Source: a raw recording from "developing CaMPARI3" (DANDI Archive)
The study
CaMPARI is a fluorescent calcium sensor that violet light converts permanently from green to red while calcium is high. It also dims reversibly when it binds calcium, the opposite sign to GCaMP. To develop CaMPARI3, the authors compared CaMPARI1 and candidate variants in mice by two-photon imaging.

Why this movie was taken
It is one of many recordings made to compare variants. It shows the visual cortex of a living mouse (phpV17-3, P60), 80 µm deep by the recording's name, expressing CaMPARI1 variant 17 from a retro-orbitally injected PHP.N-capsid virus. Excitation was at 950 nm. Visual stimuli were given, but their type and timing are not stored. Left: fluorescence; active neurons should get darker. Right: same area, fall below each pixel's 85th percentile in this clip, in noise units (1 black, 10 white); a calcium rise should light up. Faint flickering mottle is noise; tissue movement, bleaching, stray light or vessel shadows can also show. The clip covers 59.6 s in 150 frames, 0.4 s apart, each averaging 12 raw frames, with smoothing. It is a small crop and excerpt chosen using the authors' traces, so not a random sample. No motion or bleaching correction; scale not recorded.

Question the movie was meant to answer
Does the fluorescence of any cell or area change during the recording, in which direction, where and when?

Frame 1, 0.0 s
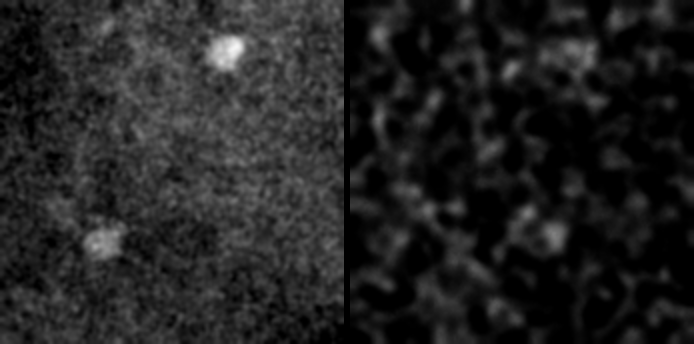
Two cell bodies stand out as compact bright spots above a fainter, grainy background, about 80 µm down in visual cortex. In mouse V1 the border between layers 1 and 2 typically lies near 120 µm [PMC7092962], so these may be layer 1 cells, which in other work are mostly sparse inhibitory interneurons, though a cell at the top of layer 2/3 cannot be excluded. They are probably neurons that took up more virus, or that hold the sensor in its brighter, calcium-free form. The diffuse haze between them is presumably neuropil: axons, dendrites and dimly labelled cells too fine to resolve here.

When a neuron fires, voltage-gated channels admit calcium, which binds CaMPARI's calmodulin domain and dims the fluorescence. Pumps and buffers then clear the calcium over roughly a second or more, and the fluorescence returns. Synaptic input from the visual pathway can drive such firing, so a response should appear as a cell or a patch of neuropil darkening and then recovering. The recording tests whether variant 17 reports this in a living brain.

At this moment the tissue is not quite at its brightest. Weak loss is scattered over the whole field and includes both cell bodies, with the upper one somewhat above its surroundings. This could be the tail of earlier activity, but one noisy frame cannot show that, and neither cell is clearly active.

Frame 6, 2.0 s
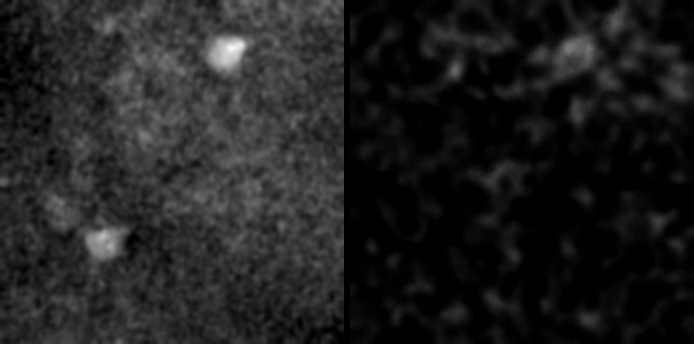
The tissue moves closer to its calcium-free, bright state during the first second or so, and then the upper neuron begins to dim. The scattered fluorescence loss seen at the start fades almost everywhere by 1.2 s, and both cell bodies and the faint third body beside the lower neuron brighten. Calcium being cleared after earlier activity could do this, though a slow change in the tissue's optics could too.

By 2.0 s a patch of loss covers the upper cell body, which has lost nearly a fifth of its brightness above the surroundings, while the lower neuron shows almost none. Weaker loss extends into the neuropil around the upper cell. If this is calcium, spikes in that one cell, perhaps with some local input, are starting to load the sensor. The small changes of cell outline are probably noise: the tissue shifts by only about 2% of a cell width, too little to cause the fall. Continued deepening with a constant shape would favour calcium further.

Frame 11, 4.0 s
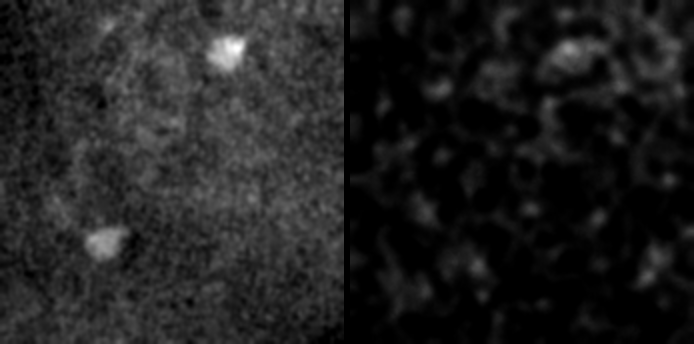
The upper neuron probably has a calcium rise here, most likely from a few spikes. Its cell body loses about a quarter of its brightness above the surroundings by 2.4–2.8 s, then recovers only partly: at 3.6–4.0 s it is still about a fifth down. Entry through voltage-gated channels would give the quick onset. Slow clearance would leave such a residue, and so would further spikes; CaMPARI1 itself is known for slow calcium unbinding [PMC6202339].

The lower neuron stays at its bright level until 3.6 s, which argues against bleaching, a change in laser power or a general change of focus. The upper cell keeps its width and shape as it dims, and the tissue hardly moves, so displacement is an unlikely cause. The neuropil does not deepen with the upper cell, so the idea of a shared local input group is weakened. By 4.0 s the situation changes: weak loss returns across the field, and the lower neuron and the faint third body start to dim together.

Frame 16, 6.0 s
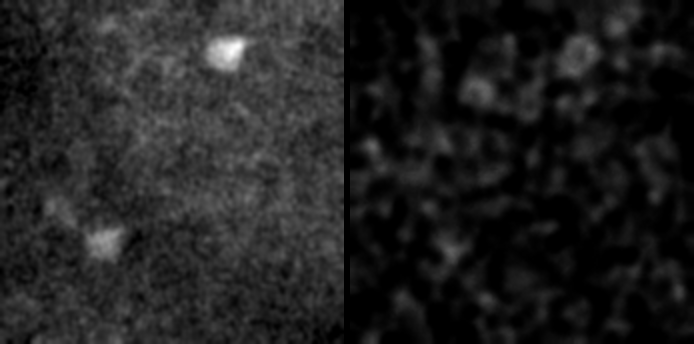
The whole area now shares a dimming, and the lower neuron joins it clearly. Between 4.0 and 4.8 s the lower neuron loses about a fifth of its brightness above the surroundings and stays there through 6.0 s, while the upper neuron, never recovered from its earlier fall, also remains about a fifth down. The neuropil falls by about 3% of its recorded brightness over the same second. The faint third body dims sharply at 4.4 s and has recovered by 6.0 s. Common visual drive reaching several cells and their neuropil could produce this, with sustained firing holding calcium up in the two bright somata.

The loss forms a band across the upper cell and looks lopsided in the lower one, but the tissue stays in place to within about 2% of a cell width and neither soma changes width, so sideways movement does not explain it. The uneven shapes are probably noise. A haemodynamic change could dim the neuropil this weakly, but is a poor explanation for a fall as large as the lower neuron's. Neuropil patches keep changing position, so the population signal is a diffuse one with no fixed hot spot.

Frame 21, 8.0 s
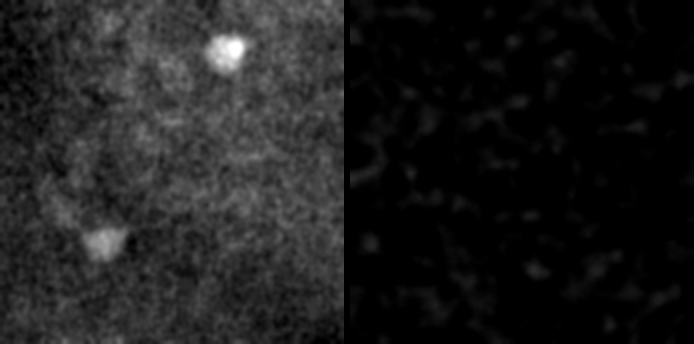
Nearly the whole tissue returns toward its bright state, so the shared dimming that began near 4 s lasts about 4 s in all. Fluorescence loss drains gradually from 6.4 s. The upper neuron regains almost all its brightness by 8.0 s, its last loss retreating to a strip along one edge at 7.2 s. The lower neuron's thin, branched loss fades over the same period, leaving it only slightly below its brightest level.

A shared fall in calcium after visual drive, as pumps empty somata and neuropil together, fits this course. Blood-volume change could add to the neuropil part. A focus change is less likely for the somata, because they brighten without changing width. Faint rounded outlines, perhaps dim neurons, grow clearer as the field brightens, as either a brighter sensor or better focus would allow. Bleaching would not restore fluorescence.

One small neuropil patch runs against the trend, strengthening at 6.8–7.2 s and vanishing by 8.0 s. It could be local dendritic or axonal calcium, but noise of similar size is common here.

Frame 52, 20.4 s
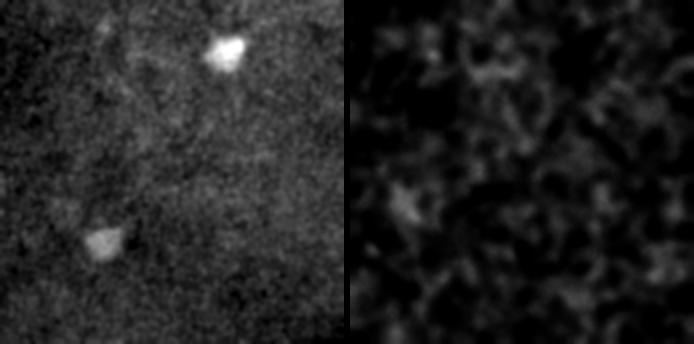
The upper neuron fires alone, then the whole tissue dims twice more. At 9.2–10.4 s the upper cell body loses about a fifth of its brightness above the surroundings and recovers by 11.2 s. The lower neuron stays at its bright level and the neuropil barely changes. A short burst of spikes in this one cell is the simplest reading, since neither movement nor blood volume would single it out.

The neuropil then falls by about 4% between 11.2 and 12.8 s, with both bright neurons dimming by about a tenth, and drains back by about 16 s. After a slight dip at 17.2 s and a bright peak at 19.2 s, a new fall begins by 20 s. The falls at about 4, 12 and 20 s are 8 s apart, which suggests a clocked visual stimulus. Related CaMPARI1 work used gratings of 4 s followed by 4 or 8 s of grey [PMC9871923], and neuropil in mouse V1 responds reliably to gratings [PMC5519560]. Vasomotion is slow as well, so this remains a guess.

At 20.4 s a compact patch of loss covers the faint third body, which had looked ring-like at 13.6–14.4 s, probably cytoplasm around a sensor-poor nucleus. Calcium could explain it, though so faint a cell is noisy.

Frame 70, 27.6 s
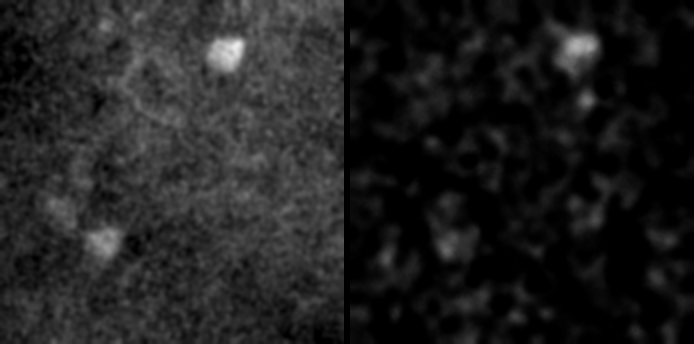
The upper neuron begins its strongest candidate calcium rise since the early seconds. It first dips by nearly a fifth at 25.6–26.0 s, while the neuropil is bright, and partly recovers by 26.8 s, probably a small event of its own. At 27.2–27.6 s its loss returns and fills most of the cell body, and the lower neuron drops by about a fifth within 0.4 s. Spikes loading both somata could do this within about a second. A small spot of loss just beyond the upper soma might be a proximal dendrite, but no process connects them.

The neuropil starts to fall at the same time, about 8 s after its fall near 20 s, so a fourth regular cycle seems to begin and a shared visual drive is plausible. Focus is a weaker alternative: the upper soma dims without broadening, although the third body stays clear.

Before this, the third body's loss deepens to about 40% of its small excess brightness at 20.8–21.2 s, the deepest patch in the field at that time, then clears by 24.0 s, when it reappears ring-like. The neuropil's diffuse loss persists to 22.8 s and is almost absent at 26.4 s.

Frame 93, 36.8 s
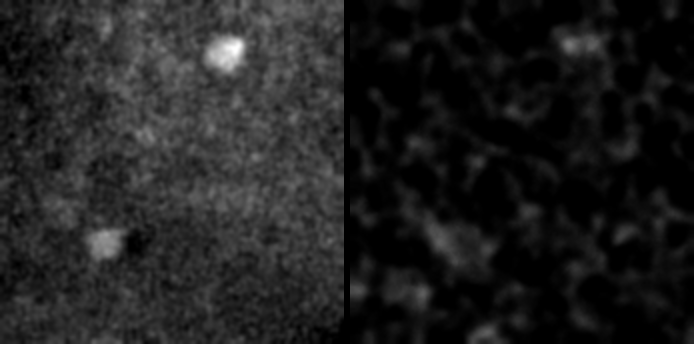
Both bright neurons now give the best evidence so far for a calcium response: each probably fires a sustained train that loads its soma for about 3.5 s, then recovers. By 28.4 s the lower neuron has lost about 44% of its brightness above the surroundings and the upper about 35%, far beyond the neuropil's 2–3%. The losses hold as plateaus, the upper one sagging slowly, until about 30.8 s. Loss also tapers from the lower soma into the tissue at 28.8–30.0 s, perhaps along a proximal dendrite, and is gone by 30.8 s while the soma stays loaded. Thin dendrites may clear calcium sooner, but noise could trim so faint a process.

Clearance and sensor unbinding would explain the recovery: the somata are about half recovered near 31.6 s and bright again by 33.6–34.0 s. Movement is an unlikely cause, because the tissue shifts by about 2% of a cell width at most and the somata fade without broadening. The onset fits the 8 s rhythm, so visual drive is likely, and this cycle's stimulus may have suited both cells.

The next cycle starts on time: at 36.0–36.4 s the lower soma falls by about a quarter, the upper by about a seventh, and the third body and neuropil dim with them.

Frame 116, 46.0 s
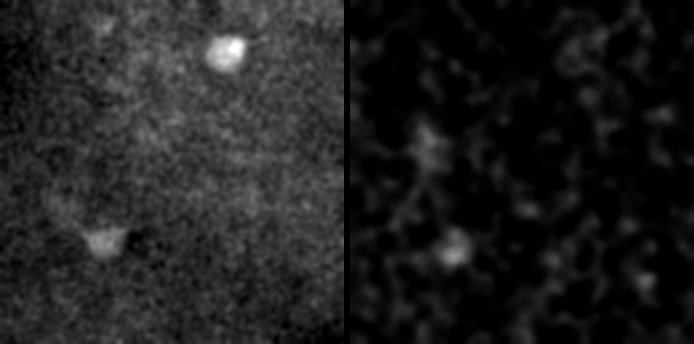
The lower neuron goes through two more calcium-like dimmings, each timed with the tissue's 8 s rhythm. The first, begun at 35.6 s, keeps it about 15–20% below its bright level until 40.0 s, then clears within about a second. A weak, sustained response to visual drive would look like this. The upper neuron drifts back toward bright by 38.8 s, apart from a slight dip near 40 s, so the two cells are not simply sharing one optical change.

By 41.6–42.8 s nearly the whole field is in its bright state, so lasting bleaching is not dominant. The neuropil then falls by nearly 5% between 42.4 and 44.4 s, about 8 s after its previous fall, with both neurons dimming modestly. Regular timing favours visually driven axons and dendrites over spontaneous vasomotion, though blood volume can also follow a stimulus.

By 45.6–46.0 s compact loss fills the lower soma, now about a quarter down, while the upper cell is already easing. A few more spikes in the lower cell would explain the difference. Its flat-topped outline is probably noise, as the tissue has not shifted. A neuropil patch with a thin strand at 46.0 s could be an active dendrite, but no matching process is visible.

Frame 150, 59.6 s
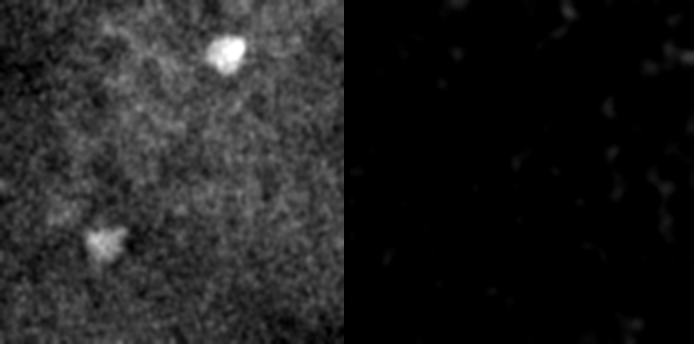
The upper neuron fires once more on its own, the lower neuron then responds with the next cycle, and the tissue ends near its calcium-free state. The lower neuron's loss at 46.0 s mostly clears by 47.2 s. From 50.4 s the upper cell dims by itself, reaching about a fifth below its bright level by 51.2–52.0 s, while the lower neuron is still bright until 51.2 s. Spikes in that one cell fit best, because the fall precedes the shared swing and the soma keeps its shape.

The neuropil falls again to 52.4 s, 8 s after its fall near 44 s, and the lower soma loses about 28% of its excess brightness by 52.8 s, recovering by 54.4–54.8 s. This makes seven successive cycles in which the lower neuron dims, strong grounds for thinking that it is visually driven. Weak loss fills the neuropil at the same moment, as a population response would, but a stimulus-locked blood change may contribute.

Diffuse loss returns at 55.6 s with both somata dimming slightly, then drains to almost nothing by 58.4–59.6 s. This late brightening again argues against dominant bleaching. The paired somatic dimming at 27.6–31.2 s remains the best response in the clip.

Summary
In this cortex, spikes open voltage-gated calcium channels. Calcium then binds CaMPARI and dims it, and clearance plus sensor unbinding restores the brightness. Two bright cell bodies, probably neurons near or within layer 1, sit in dim neuropil with a fainter third body.

The neuropil dims weakly, by about 2–5%, every 8 s: falls begin near 4, 12, 20, 28, 36, 43–44 and 51–52 s. The lower neuron dims in all seven cycles, by about 10% to 44% of its brightness above the surroundings. The strongest event is shared: from 27.6 to about 31.2 s both somata dim (lower about 44%, upper about 35%), and both recover by 33.6–34.0 s. A sustained train of spikes during a stimulus could do this. The upper neuron also dims alone, or ahead of the tissue, at 2.0–2.8, 9.2–10.4, 25.2–26.4 and 50.4–52 s. The third body dims most at 20.4–21.2 s.

The tissue ends bright at 59.6 s, so bleaching is not dominant.

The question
Yes, fluorescence changes: it falls, the direction expected for calcium-bound CaMPARI, and recovers. The clearest case is both bright neurons at 27.6–31.2 s. The lower neuron's repeated 8 s dimming and the upper neuron's solitary falls of about a fifth to a quarter at 2.4–2.8, 9.6–10.0 and 51–52 s are next. The neuropil changes are small and diffuse, but regular, and in two other recordings of this variant the neuropil keeps nearly the same phase relative to the start of recording. A visual stimulus is the likely clock.

Sideways movement cannot explain the somatic falls: the tissue shifts by about 2% of a cell width at most, and the cells fade without changing width or shape. A small focus change or stimulus-locked blood absorption is not fully excluded, especially for the neuropil. The movie alone cannot prove that calcium caused the dimming, because stimulus times are missing and no calcium-insensitive reference was recorded. Nor can it rank variant 17 against others.

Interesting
1. The 8 s rhythm matches known protocols. Earlier V1 indicator work used 4 s of blank then 4 s of drifting grating, 40 trials in 320 s [PMC4846379], and related CaMPARI1 recordings used 4 s gratings with 4 or 8 s of grey [PMC9871923]. If this recording ran at 30 Hz, as its timing implies, its 9640 frames last 321 s, and the main event fills the second half of one 8 s trial. Confidence that the rhythm is stimulus-driven is moderate to high. Stimulus timestamps, darkness controls and vessel imaging would separate it from vasomotion, which is also slow.

2. The lower neuron dims in every cycle but strongly in only one of seven, and the upper neuron's largest fall comes in that same cycle. Both may prefer the same grating direction, which in an eight-direction sequence would recur only about once a minute. Confidence is low to moderate from one strong trial. Sorting all 40 trials by direction would test it.

3. The third body sometimes looks ring-like, whereas the two bright somata look filled. The bright cells may carry sensor in their nuclei, perhaps through high expression, which could alter calcium buffering and response kinetics. Focal depth could equally explain it, so confidence is low. A z-stack with a nuclear marker, then comparing kinetics across expression levels, would help.

